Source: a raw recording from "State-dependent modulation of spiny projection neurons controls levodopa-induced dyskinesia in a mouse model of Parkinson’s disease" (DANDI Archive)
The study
The authors image acetylcholine release in acute sagittal slices of dorsolateral striatum from unlesioned, 6-OHDA-lesioned and lesioned, levodopa-treated mice, and test its control by dopamine D2 receptors.

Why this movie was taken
It is one of many recordings comparing these states, not chosen for what it shows. The male wild-type C57BL/6J mouse had a one-sided 6-OHDA lesion, then repeated levodopa; slices were cut 24-48 h after the last dose (off-state). GRAB-ACh3.0, delivered by virus, brightens with extracellular acetylcholine (two-photon, 920 nm). Four columns are separate single trials at one site, aligned on the stimulus; the field can shift between them. Baths, left to right: no drug, 50 nM dopamine, 10 µM quinpirole (D2 agonist), 10 µM sulpiride (D2 antagonist); columns 2-4 were filmed 13, 20 and 34 min after column 1; washout is not stated. Top: smoothed fluorescence. Bottom: more heavily smoothed dF/F against each trial's pre-stimulus mean, -10% (black) to +43% (white), background not subtracted. One 1 ms, 0.3 mA pulse at 2.9 s, electrode about 200 µm away, outside the field. 41 frames, 0-7.986 s, each scanned line by line over 0.2 s, so a straight band just after the pulse can be a scan artefact. Displayed pixels 0.173 µm. Motion and bleaching uncorrected.

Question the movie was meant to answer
Does sensor fluorescence change after the pulse, by how much and for how long, and does this differ between baths?

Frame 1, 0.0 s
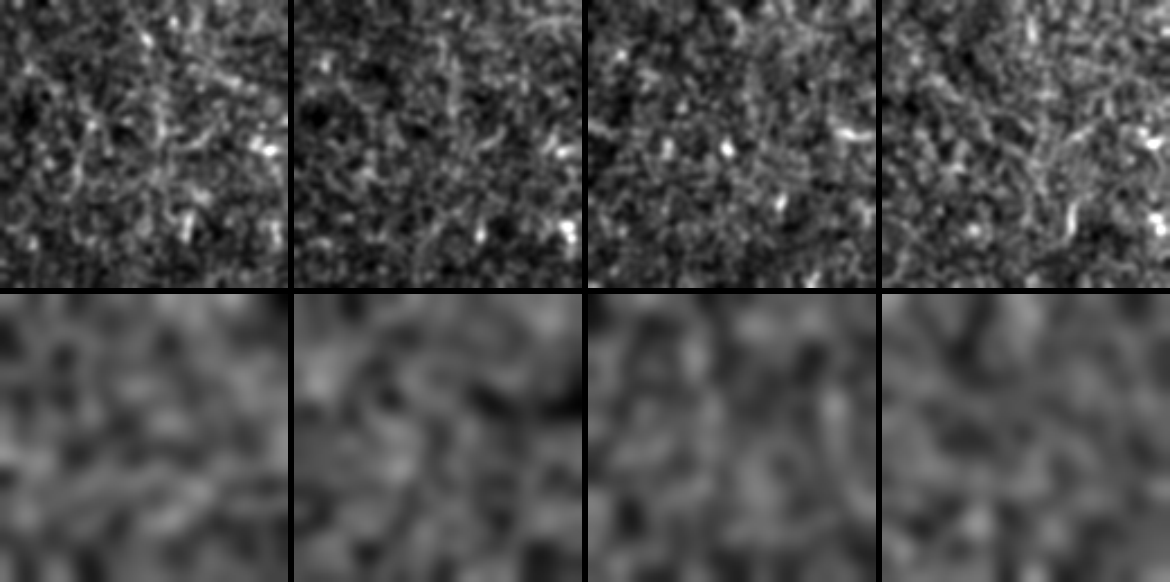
Cholinergic interneurons, only a few percent of striatal neurons, supply most of the acetylcholine in this dorsolateral striatum through dense axonal arbors. Known from other work, they fire spontaneously, acetylcholinesterase clears their transmitter quickly, and D2 receptors on them restrain firing and release. The 6-OHDA lesion should have removed most dopamine axons, and thus most of that natural brake, while repeated levodopa may have further altered the interneurons or their D2 signalling. The pulse will probably excite cholinergic axons directly. Dopamine and quinpirole test whether D2 receptors can still curb release, and sulpiride tests whether any D2 restraint remains to be lifted.

The tissue is now unstimulated, 2.9 s before the pulse. GRAB-ACh3.0, a muscarinic-receptor-based membrane sensor, marks fine neurites and scattered bright spots in the neuropil, probably processes and membrane accumulations of the sensor, so brightness here reflects expression as well as acetylcholine. All four dF/F maps start about 6-7% above their own pre-stimulus mean. A lift of the same size whatever the D2 drug probably reflects the sensor at the start of illumination, not shared high tonic acetylcholine. On top of it lies low-contrast mottling with no release site. Similar landmarks recur under no drug, dopamine and sulpiride, but the quinpirole trial shows partly different neuropil, so baths compare best as field averages.

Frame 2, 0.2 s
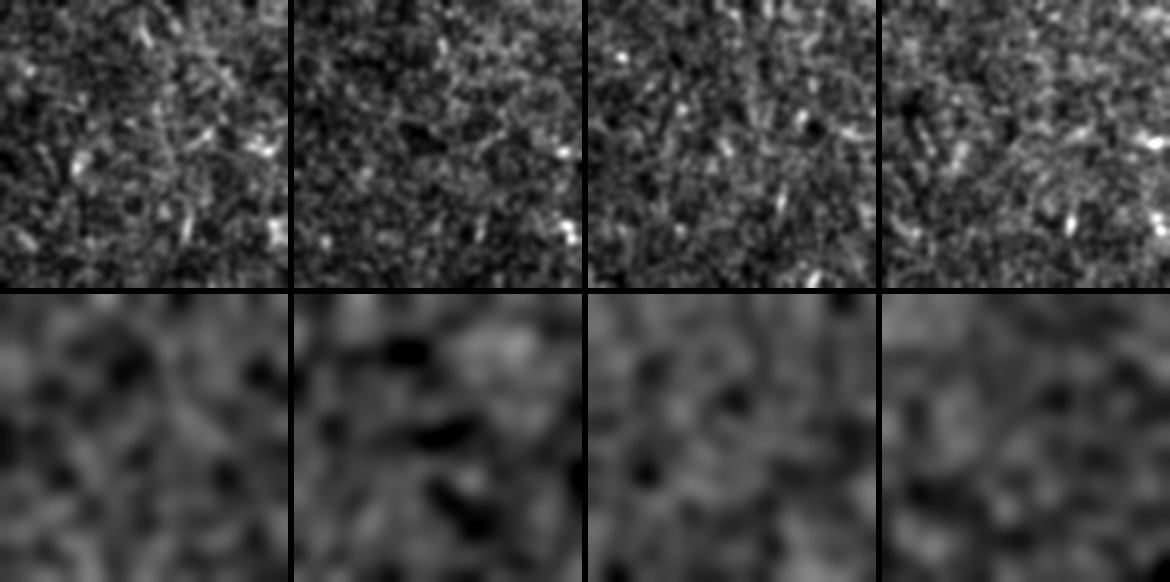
The tissue is still unstimulated, yet the sensor's fluorescence is falling together in all four baths: within one scan the field averages have dropped by about 2-4%. Tonic acetylcholine is unlikely to fall equally with D2 receptors activated, blocked or left alone. Three other recordings of this dataset with the same 2.9 s lead-in begin with the same fall, so bleaching or reversible photochemistry of the sensor at the start of illumination is the likelier cause. The brightest sensor-rich spots stay put in the raw images.

Over this shared fall, the fine mottling has rearranged. The dopamine trial has a few new dark patches several micrometres across, probably noise in dim neuropil, where few photons make dF/F swing widely. Nor would these patches show D2 inhibition: dopamine was already in the bath, and any steady restraint of the interneurons would be folded into that trial's baseline. Spontaneous firing may well continue, but this interval does not resolve it.

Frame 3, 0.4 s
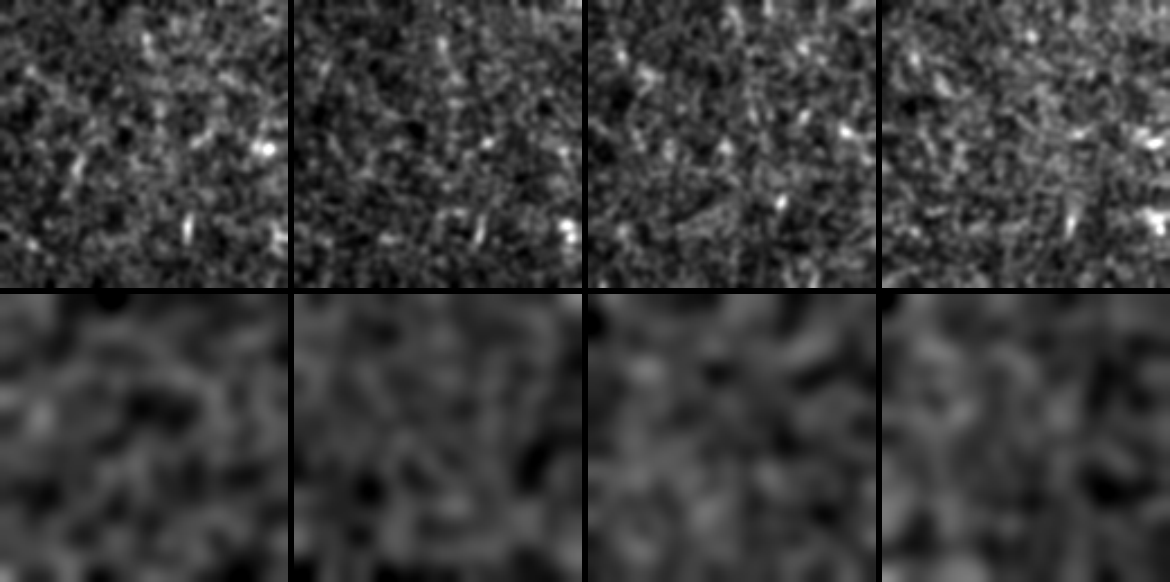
The sensor goes on dimming in every bath as the slice rests, about 2.5 s before the pulse: each field average is now only 1-2% above its pre-stimulus mean, down from about 6-7% at the first scan. Because the fall is shared and smooth, it looks like the sensor settling under the laser and gives no evidence of changing acetylcholine release. The dark patches in the dopamine trial have gone and smaller ones have appeared elsewhere, as expected of noise. The sensor-rich processes and bright spots hold their positions within each trial, so the tissue is not visibly drifting over this interval.

The neuropil in sulpiride is brighter in raw fluorescence than in dopamine, by about 17% of the recorded signal. Blocking residual D2 restraint could raise tonic acetylcholine, but a small change in focal plane or field, or in sensor level over the intervening 21 min, could do the same. Because each dF/F map is referenced to its own trial, it cannot separate these possibilities, and only the evoked response can be compared fairly.

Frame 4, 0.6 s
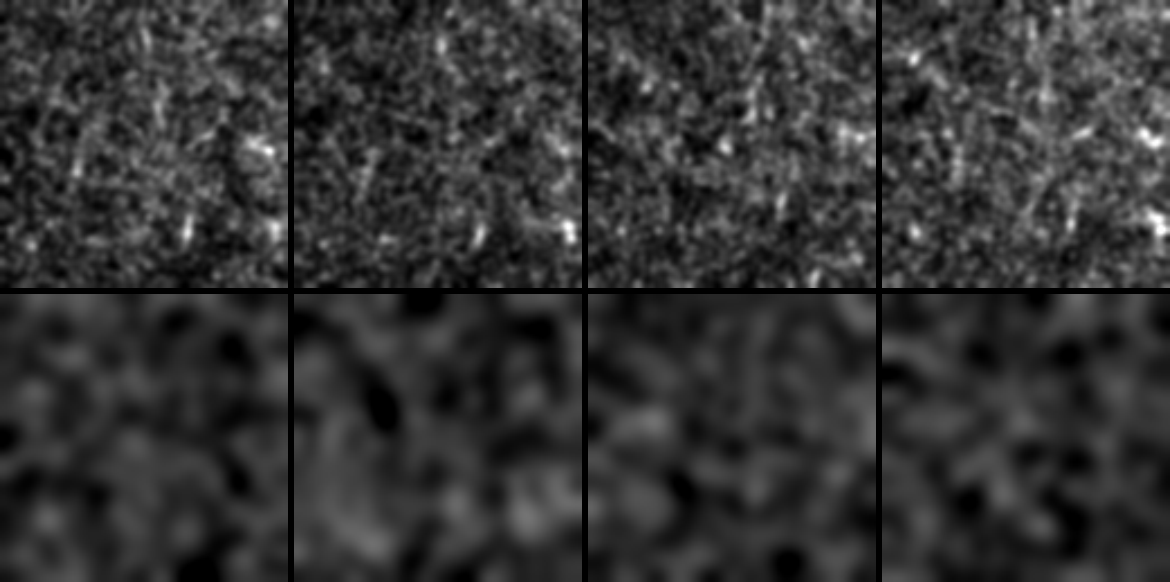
The shared dimming of the sensor has nearly run its course: all four field averages have fallen again, to within 1% of their pre-stimulus means, with the pulse about 2.3 s away. No bath departs from this common course in a way that suggests acetylcholine release. A broad paler area and a smaller pale patch have appeared in the dopamine trial, beside a new dark one. Spontaneous release could brighten GRAB-ACh3.0 locally, but the raw neuropil there has no matching new bright structure, and similar fluctuations of both signs occur in the other baths, so photon noise is the likelier cause. A synchronous burst of the interneurons would probably lift much of the field, because their arbors overlap densely, and no such rise is visible. Their steady or unsynchronised firing remains hidden in the baseline.

The main sensor-rich processes persist in every trial. In quinpirole, a short bright process and a nearby bright spot sit much as in the other baths but displaced by about 2-3 µm, so that trial may sample largely overlapping neuropil rather than a separate patch.

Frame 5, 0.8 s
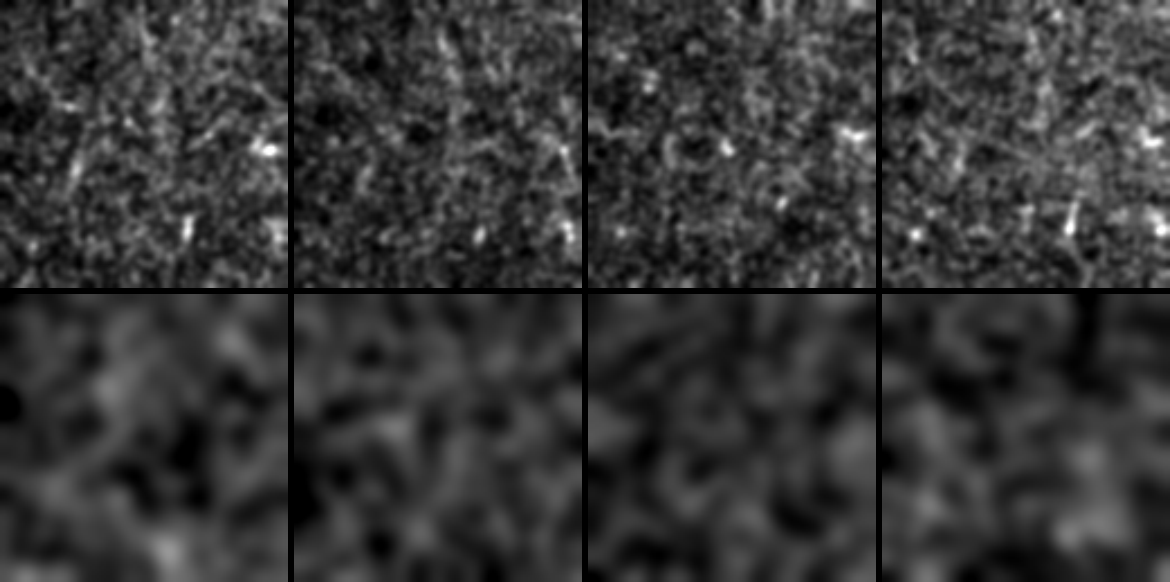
Acetylcholine remains without a coherent change in any bath, about 2.1 s before the pulse, and the sensor's early dimming has paused. The broad pale area in the dopamine trial has broken up within one scan. That fits noise, though one scan is too long to exclude a small release that was cleared quickly.

The sulpiride trial now has a pale dF/F patch several micrometres across, and this one lies over a short sensor-rich process that also looks brighter in the raw image. Spontaneous release beside that process is possible, and blocking D2 receptors could favour it. A slight focal shift or photon noise in a bright structure would look the same, however, and the no-drug trial has pale patches of similar size without any drug. Field averages moved by no more than about 2%, so nothing here shows synchronous interneuron firing.

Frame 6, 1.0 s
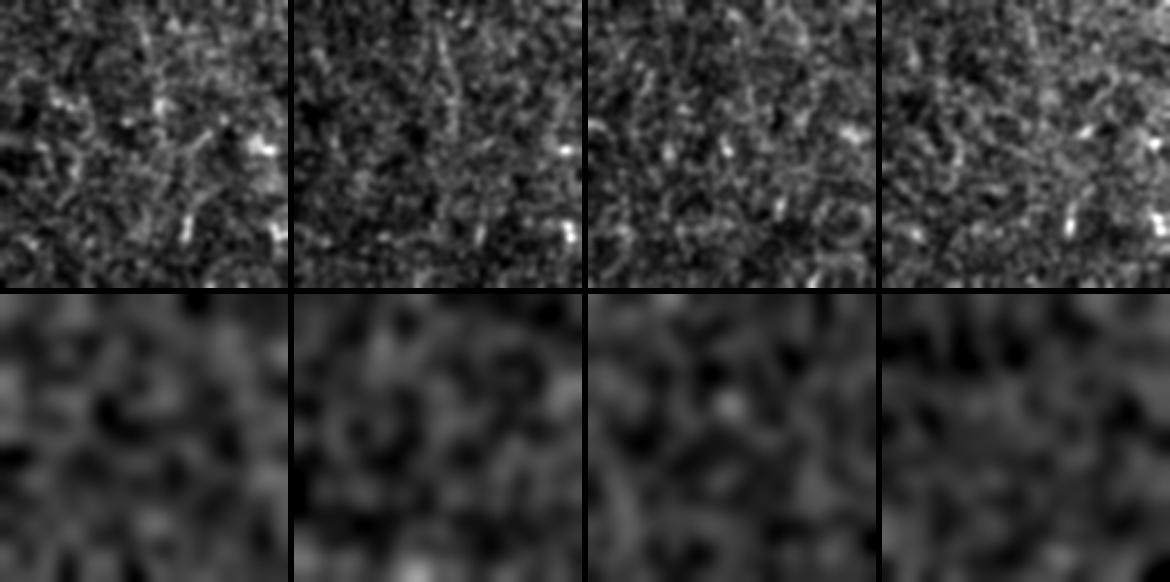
Acetylcholine still shows no coherent change in any bath, about 1.9 s before the pulse. The candidate release site under sulpiride did not persist: within one scan the pale dF/F patch has largely faded, and the sensor-rich process beneath it has dimmed to a short bright segment. A brief local release, quickly hydrolysed, could end this fast, but so could photon noise in a bright structure. The patch therefore gives no clear evidence that D2 blockade has unmasked spontaneous release.

New small pale spots in the dopamine and quinpirole trials are of similar size and deserve the same caution. Fluctuations of this size thus occur with D2 receptors either activated or blocked, and they set the noise level that a local signal must exceed.

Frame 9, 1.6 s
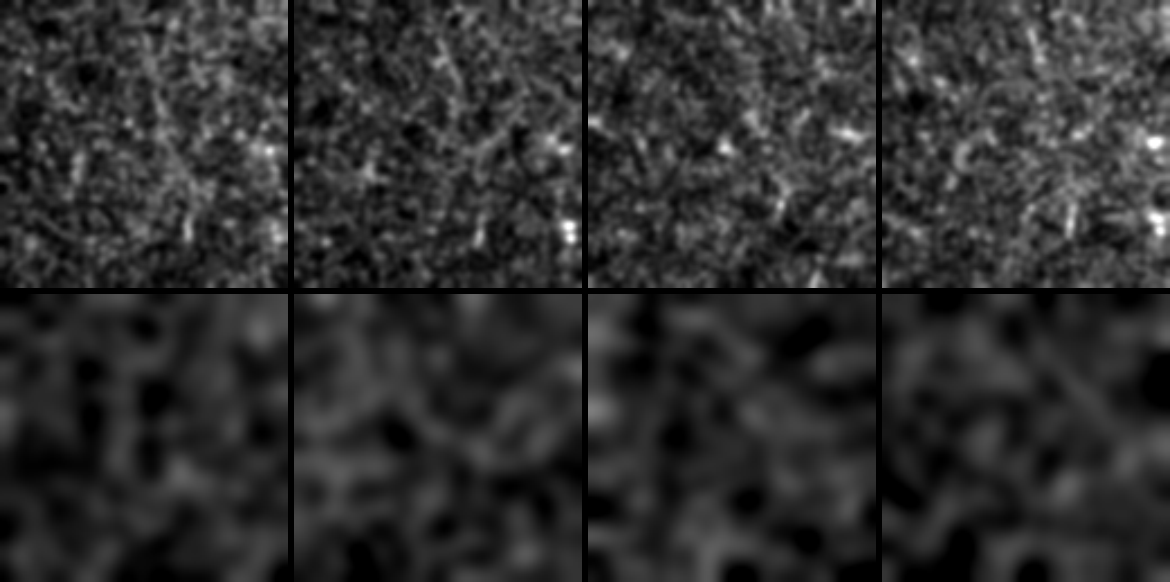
The resting sensor signal has continued to settle, and by 1.6 s, about 1.3 s before the pulse, it lies some 1.5-2.7% below the pre-stimulus mean in every bath. The no-drug trial got there later than the others: it held a plateau about 1% above the mean from 0.8 to 1.2 s, with much of its dF/F map paler at 1.2 s, and then fell. Brief unsynchronised release in that trial could delay the decline, and without drug little restrains it. The extra is only 2-3%, however, and it rides on the shared fall, so it cannot be called release with confidence. Nor does the later darkening show a fall in tonic acetylcholine, because all baths share it.

Sensor-rich processes stay in place within each trial, with no obvious drift. In quinpirole, the short process and its neighbouring bright spot again recur with a small offset, but the bright accumulation lying beside that process in the other baths is missing. The quinpirole plane therefore probably differs slightly in depth as well as sideways, which limits site-by-site comparison of evoked release.

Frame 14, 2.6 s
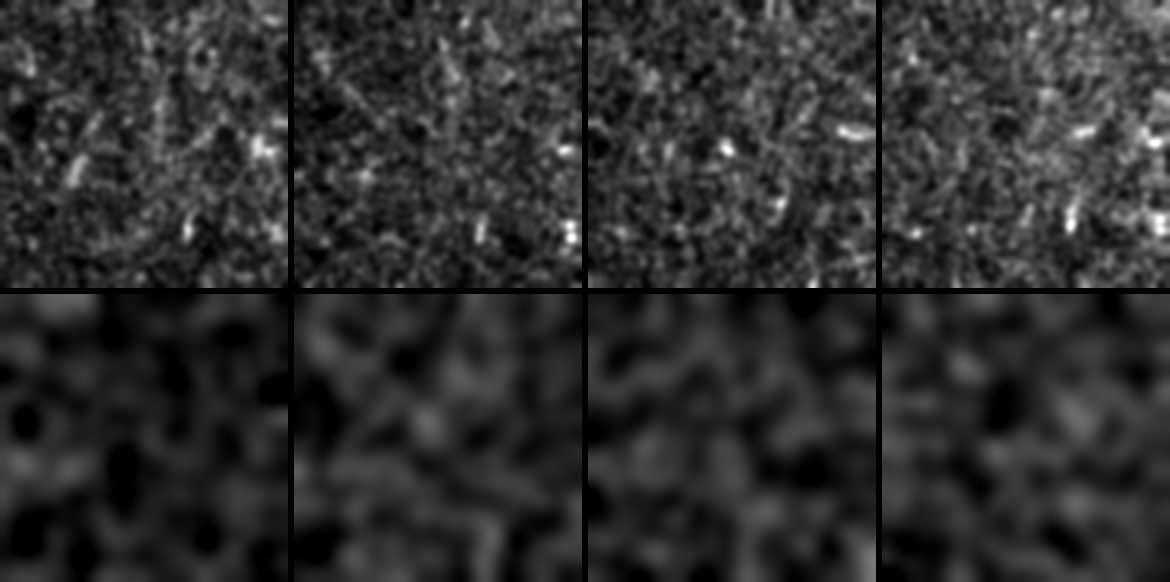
Acetylcholine shows no sustained or field-wide change in any bath up to about 0.3 s before the pulse. The interneurons may be firing tonically, but any such release is already part of each trial's baseline. The no-drug map is somewhat darker at 2.6 s than in the preceding scans, by about 2% on average. One low scan is not evidence of a pause in cholinergic firing, and its sensor-rich processes remain bright, one of them even sharper than at 1.6 s.

In quinpirole, the bright spot and the short process near it both faded at 2.2 s and were back by 2.6 s. A brief focal shift or photon noise explains this better than acetylcholine falling and recovering at both sites.

The early dimming of the sensor had ended by about 1.6 s, and since then the field averages have been roughly level. Evoked release should therefore stand out as a field-wide rise above these last scans, which make a fairer reference than the whole pre-stimulus mean.

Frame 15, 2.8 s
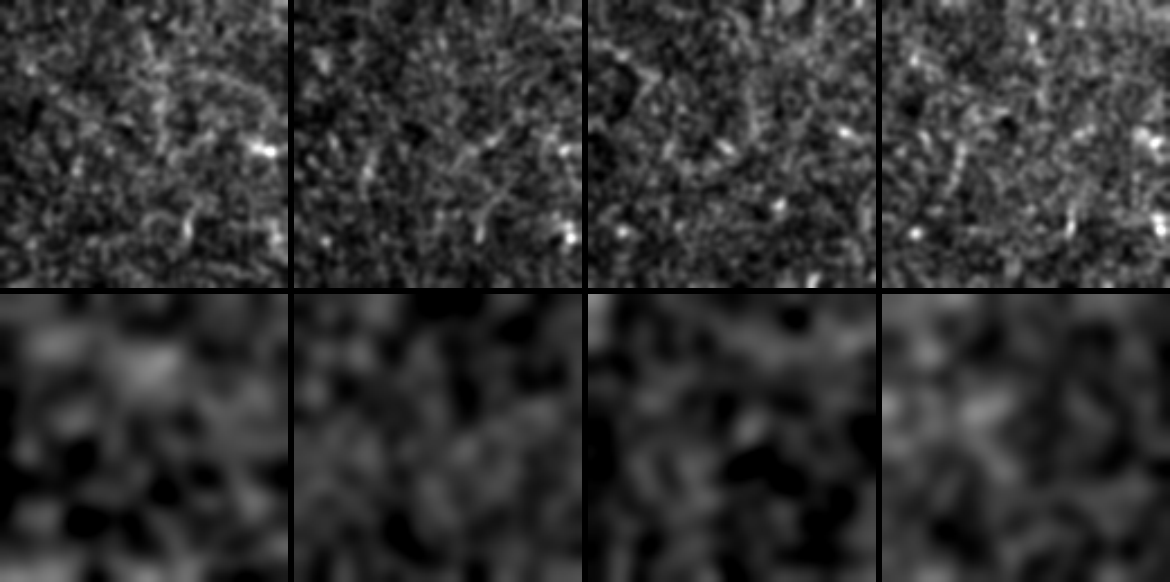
Acetylcholine has not yet risen clearly in any bath, although the pulse is due about now. If 2.8 s marks the start of this scan, the pulse falls about halfway through it and only the later lines could carry a response. No bath shows a straight-edged brightening of that kind. The sensor also needs some time to bind transmitter and brighten, so a missing early rise does not mean that release failed.

The no-drug and sulpiride fields are each about 2-2.5% brighter than the mean of their last few scans, while dopamine and quinpirole are not. The rise is not an early evoked response: without drug it does not build along the scan, and under sulpiride it is strongest in the first lines and fades towards the last. Small spontaneous release where no D2 agonist is present could do this, and under sulpiride the fading course would suit it, but one scan of this size is only suggestive.

Under sulpiride, a pale patch overlies a thin process that has become clearer. A process at the matching place also sharpened in dopamine but dimmed without drug, so sharpening alone does not show release unmasked by D2 blockade.

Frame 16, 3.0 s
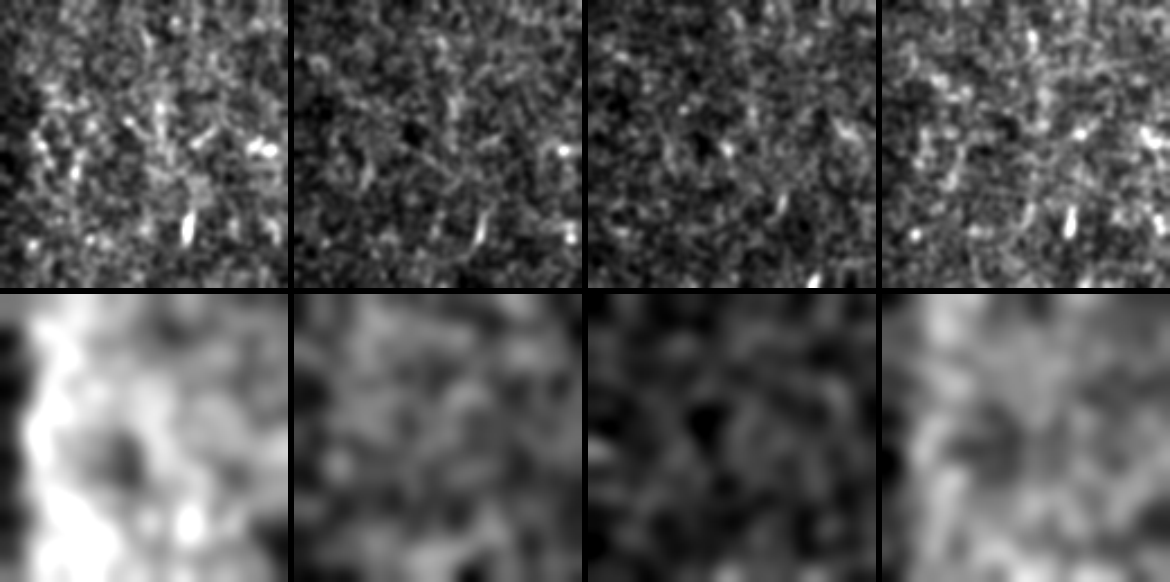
The pulse has now evoked acetylcholine release, and its size depends on the D2 receptor bath. Compared with the last scans before the pulse, the GRAB-ACh3.0 field is about 27% brighter without drug, 17% in sulpiride and 9% in dopamine, all far beyond the earlier fluctuations of under 1%. Quinpirole gains only about 1%, at the limit of noise. The main sensor-rich processes stayed in place, so a tissue shift is unlikely.

This order is what D2 receptors still able to curb cholinergic release would produce, despite the lesion and levodopa: 50 nM dopamine leaves about a third of the no-drug response and the full D2 agonist almost none. Sulpiride not exceeding no drug gives no sign of remaining D2 restraint on evoked release, though these are single trials, with possible rundown and carry-over between baths.

The dark strip along one edge, clearest in no drug and sulpiride, probably consists of lines scanned before the sensor responded, within about 20 ms of the start of this scan. The bright band beside it, where line averages reach about 40% without drug, should therefore not be read as a release hotspot.

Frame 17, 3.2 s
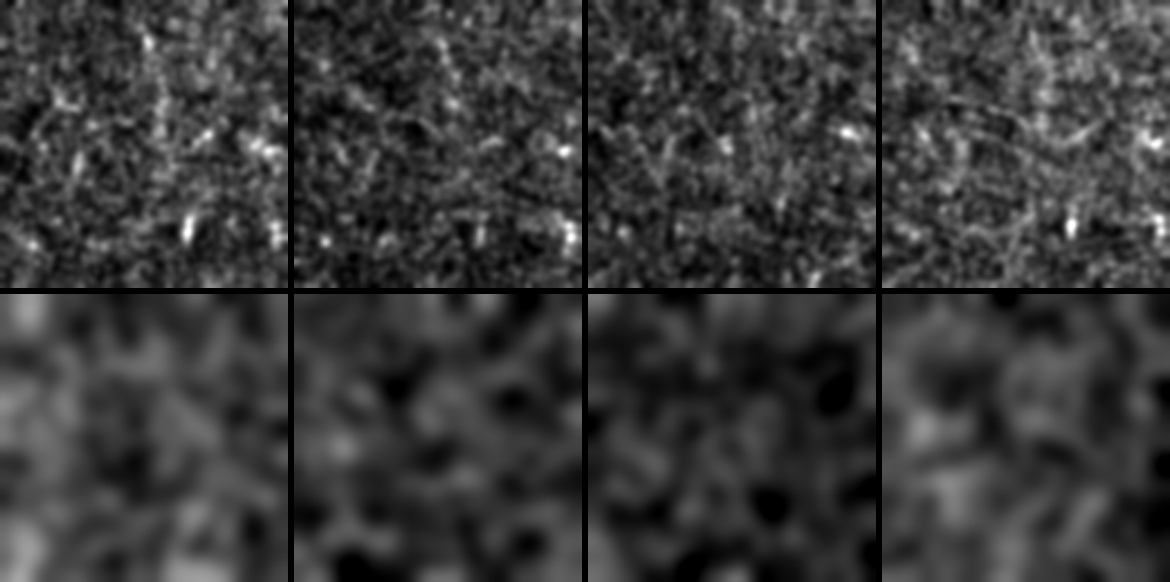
Acetylcholine is already being cleared, equally fast in every bath that responded. Within one scan the evoked GRAB-ACh3.0 signal has dropped to about a quarter of its size: to some 8% without drug, 4% in sulpiride and 2% in dopamine. Read line by line, the decay has a time constant near 0.15 s in all three. D2 receptors therefore set how much transmitter is released and leave its removal unchanged. Acetylcholinesterase probably ended the transmitter pulse quickly, with the sensor's unbinding shaping the visible decay.

That decay runs through the scans themselves: the no-drug field dimmed away from the early-scanned edge at 3.0 s, and that edge now starts a little below the level where the last scan ended. The earlier bright band was thus probably the response peak caught in time. A purely electrical artefact would be expected in quinpirole too, where no clear response appeared.

Quinpirole is back at its pre-pulse level, consistent with strong D2 restraint of release. So rapid a decay also means that a small spontaneous event could come and go within one or two scans.

